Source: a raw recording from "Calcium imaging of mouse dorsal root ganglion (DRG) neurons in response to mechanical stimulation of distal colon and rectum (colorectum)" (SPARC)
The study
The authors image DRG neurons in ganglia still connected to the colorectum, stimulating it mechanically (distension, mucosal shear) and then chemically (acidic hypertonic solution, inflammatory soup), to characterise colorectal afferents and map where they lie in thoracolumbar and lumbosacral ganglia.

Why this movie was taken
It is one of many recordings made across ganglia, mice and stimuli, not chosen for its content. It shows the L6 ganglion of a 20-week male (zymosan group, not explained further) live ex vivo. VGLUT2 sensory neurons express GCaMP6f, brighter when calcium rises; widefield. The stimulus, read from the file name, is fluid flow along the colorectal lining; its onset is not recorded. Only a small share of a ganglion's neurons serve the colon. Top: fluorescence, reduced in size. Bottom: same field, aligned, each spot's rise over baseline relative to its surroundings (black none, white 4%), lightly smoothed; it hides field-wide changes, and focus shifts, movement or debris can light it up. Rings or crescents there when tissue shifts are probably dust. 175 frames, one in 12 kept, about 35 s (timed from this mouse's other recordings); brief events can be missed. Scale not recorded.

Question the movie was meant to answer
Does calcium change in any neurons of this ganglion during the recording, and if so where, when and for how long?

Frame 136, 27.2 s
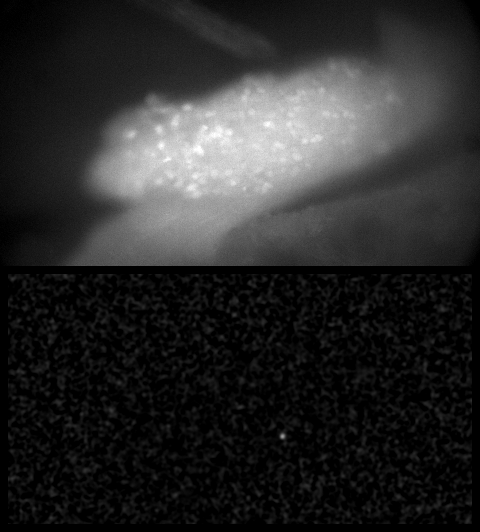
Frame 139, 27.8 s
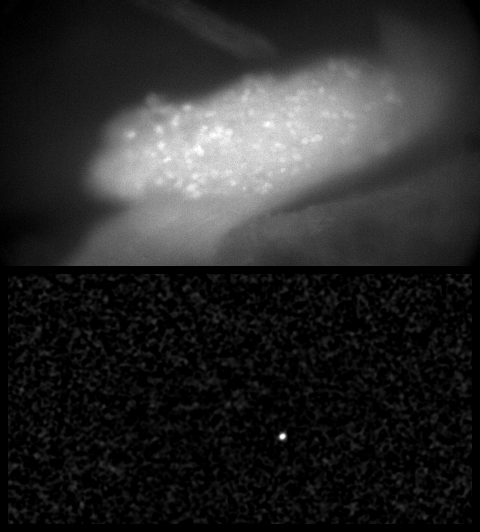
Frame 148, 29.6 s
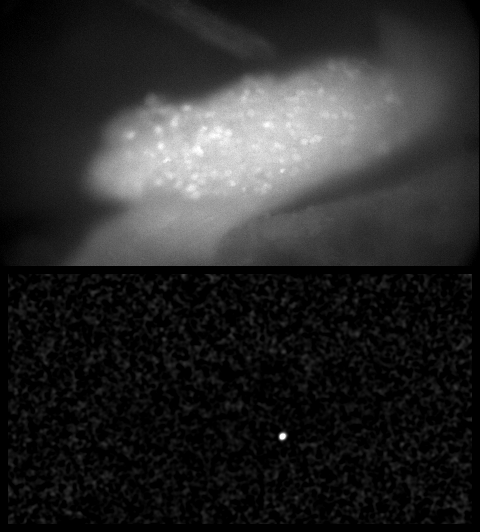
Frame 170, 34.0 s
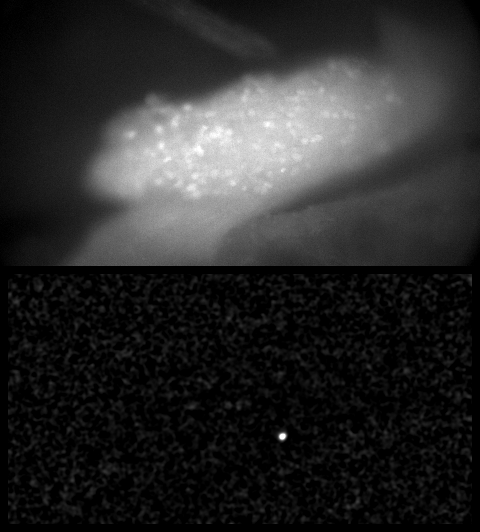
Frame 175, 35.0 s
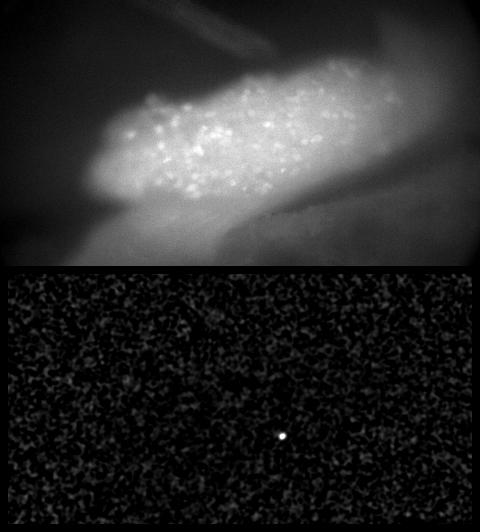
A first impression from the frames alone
One neuron goes from silence to more than 8 s of raised calcium, built up in steps, while its neighbours stay quiet. Seen: a compact, fixed, soma-sized spot appears at about 26.2-26.4 s, reaches about 3% by 26.6 s and dips by 27.2 s. It climbs past the map's 4% limit by 27.8 s and again by 29.6 s, and is still raised at 35.0 s. A matching soma brightens by about 10-11% in the fluorescence. Established: GCaMP6f signals in these somata usually clear in 1-2 s, and mucosal afferents typically answer stroking with a brief burst. Inference: spikes kept arriving, in repeated bursts or one uneven train. This is longer than a brief mucosal response would predict, so it suggests a slowly adapting or sensitised ending, continuing flow, or spontaneous discharge. The stimulus onset is unknown, so the movie cannot choose between these.

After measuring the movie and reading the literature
One gut-ganglion neuron fires on; cause untested
One small nerve cell in a mouse ganglion that supplies the colon became active and stayed active for at least 9 seconds until the movie ended; the same cell was active in 3 of 4 recordings of that ganglion but rose during only 1 of 2 fluid-flow recordings, so what set it off is unknown.

What set this neuron off could not be tested: there is no valve log, recording order, no-stimulus recording or nerve block. What can be shown is the following.

One soma in the L6 ganglion, indistinguishable from its surroundings at rest, rises to 6% at 26.6 s, dips to 3%, rises to 10%, dips to 7%, reaches 14.5% at 29.6 s and stays at about 10-14% until the file ends. Elsewhere in the ganglion the largest late change is 0.98% against its 10.6%. The signal is in the unsmoothed fluorescence, so the map's smoothing and scaling did not produce it; movement, realignment flips and a lamp step were tested and are too small or of the wrong sign. The observation is confirmed for one cell and one event.

Continued calcium entry is the better reading. A smooth rise-and-decay curve fits badly. The same soma decays with tau 2.5 s in another recording, whereas a passive plateau here would need about 19 s, and the plateau fluctuates more than noise. Two measurements limit this: the plateau drifts down slowly, and the 2.5 s decay came from a smaller signal in another focal layer. Spiking is inferred; rates cannot be read at five frames per second.

The soma, identified to within 0.8 px, is active in 3 of 4 recordings of this ganglion but rises during only 1 of 2 shear recordings; in the other it is already raised at time zero and decays. In Lyr1 distension it is raised in 2 of 3 inferred gaps between pressure steps and strongly after the last, but the third gap is flat, one bump is within motion artefact, and Lyr0 distension shows nothing at three phases. A release response therefore has 3 of 7 phases, and I give it 8% as the novel reading. Irregular ongoing discharge or after-discharge is favoured at 0.55; a variable flow response remains at 0.25.

Long duration is not peculiar to this cell or proof of zymosan sensitisation: in the one other shear movie opened, three cells of a saline mouse's T13 ganglion stay raised for about 7-22 s, all near the file end; the weakest averages 2.96% against a null maximum of 1.86%.

The nearest paper opened, PMC6513768, already shows that transients clear in 1-2 s and summate above 0.5 Hz; PMC11017743 already reports spontaneous DRG calcium activity, with the lidocaine control missing here. What is left as new is one soma with a long bout that did not repeat with the stimulus. The source papers' figures were unavailable. This is a real but ordinary event: a new case of a known kind.

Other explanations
1) Tonic, delayed or variable response to flow or its offset (0.25). For: 1 of 2 L6 shear recordings shows it. Against: Lyr1 shear is flat after its initial decay (0.03% at 25-35 s). The first movement at about 4.2 s is 22 s before onset, but whether that marks flow onset is not known.
2) Response to pressure release or emptying (0.15). For: in Lyr1 distension the soma is raised in 2 of 3 inferred gaps (1.03 +/- 0.16% at 10.9-13 s; 1.31 +/- 0.29% at 24-25.2 s), back to -0.05% during the following step (25.5-30 s), and 5.5% after the last release. Against: the third gap is -0.37%; the 24-25 s bump is within motion artefact (0.3% of null spots as high); Lyr0 distension shows nothing at all 3 phases tested (-0.12, 0.23, 0.22%). So 3 of 7 phases, one doubtful; gap times are read from movement and brightness, not a log.
3) One large influx with slow clearance (0.05): disfavoured by dips, plateau fluctuation and the 2.5 s decay; not fully excluded (see above).
4) Focus, movement, debris, lamp (0.02): tested, rejected for the main event.
5) Zymosan sensitisation: a modifier, not testable with one zymosan ganglion; not required, since 3 cells in a saline T13 ganglion also stay raised.
6) Cell damage: not tested; return to baseline in Lyr1 shear argues against lasting overload.

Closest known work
NEAREST: PMC6513768 (opened in passages), same laboratory, L6 colorectal afferents with GCaMP6f, distension and shear. Same: transients clear in 1-2 s and summate above 0.5 Hz, which explains a raised plateau. Differs: evoked responses used for classification; no bout followed across recordings in the passages read. Left as new: only one soma with a long, unrepeatable bout. PMC7991386 (opened): newer microscope, same kind of data. PMC6288476 (opened in passages): review; mucosal afferents generally silent at rest with a brief burst to stroking, unlike this cell. PMC11017743 (opened in passages): spontaneous calcium transients in L4 DRG of inflamed mice, confirmed by lidocaine block; differs by in vivo, GCaMP6s, paw inflammation, and by having the block that is missing here.

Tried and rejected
Rejected for the main event: motion, realignment flips, duplicated frames, saturation, lamp step, neighbour crosstalk. Single influx with slow clearance is disfavoured, not fully excluded. Lyr0 and Lyr1 as simultaneous planes of one trial: soma traces and movement differ, so treated as separate recordings. Spike times by deconvolution: over-fitted, not used. Flow onset from movement: only a small shift at about 4.2-4.8 s; jitter after 22 s looks like integer realignment of slow drift. The L5 patch was dropped as not a cell. Corrected from the first version: T13 durations are about 7-22 s (not 8-20), and one Lyr1 distension gap and all Lyr0 distension phases count against a release response.

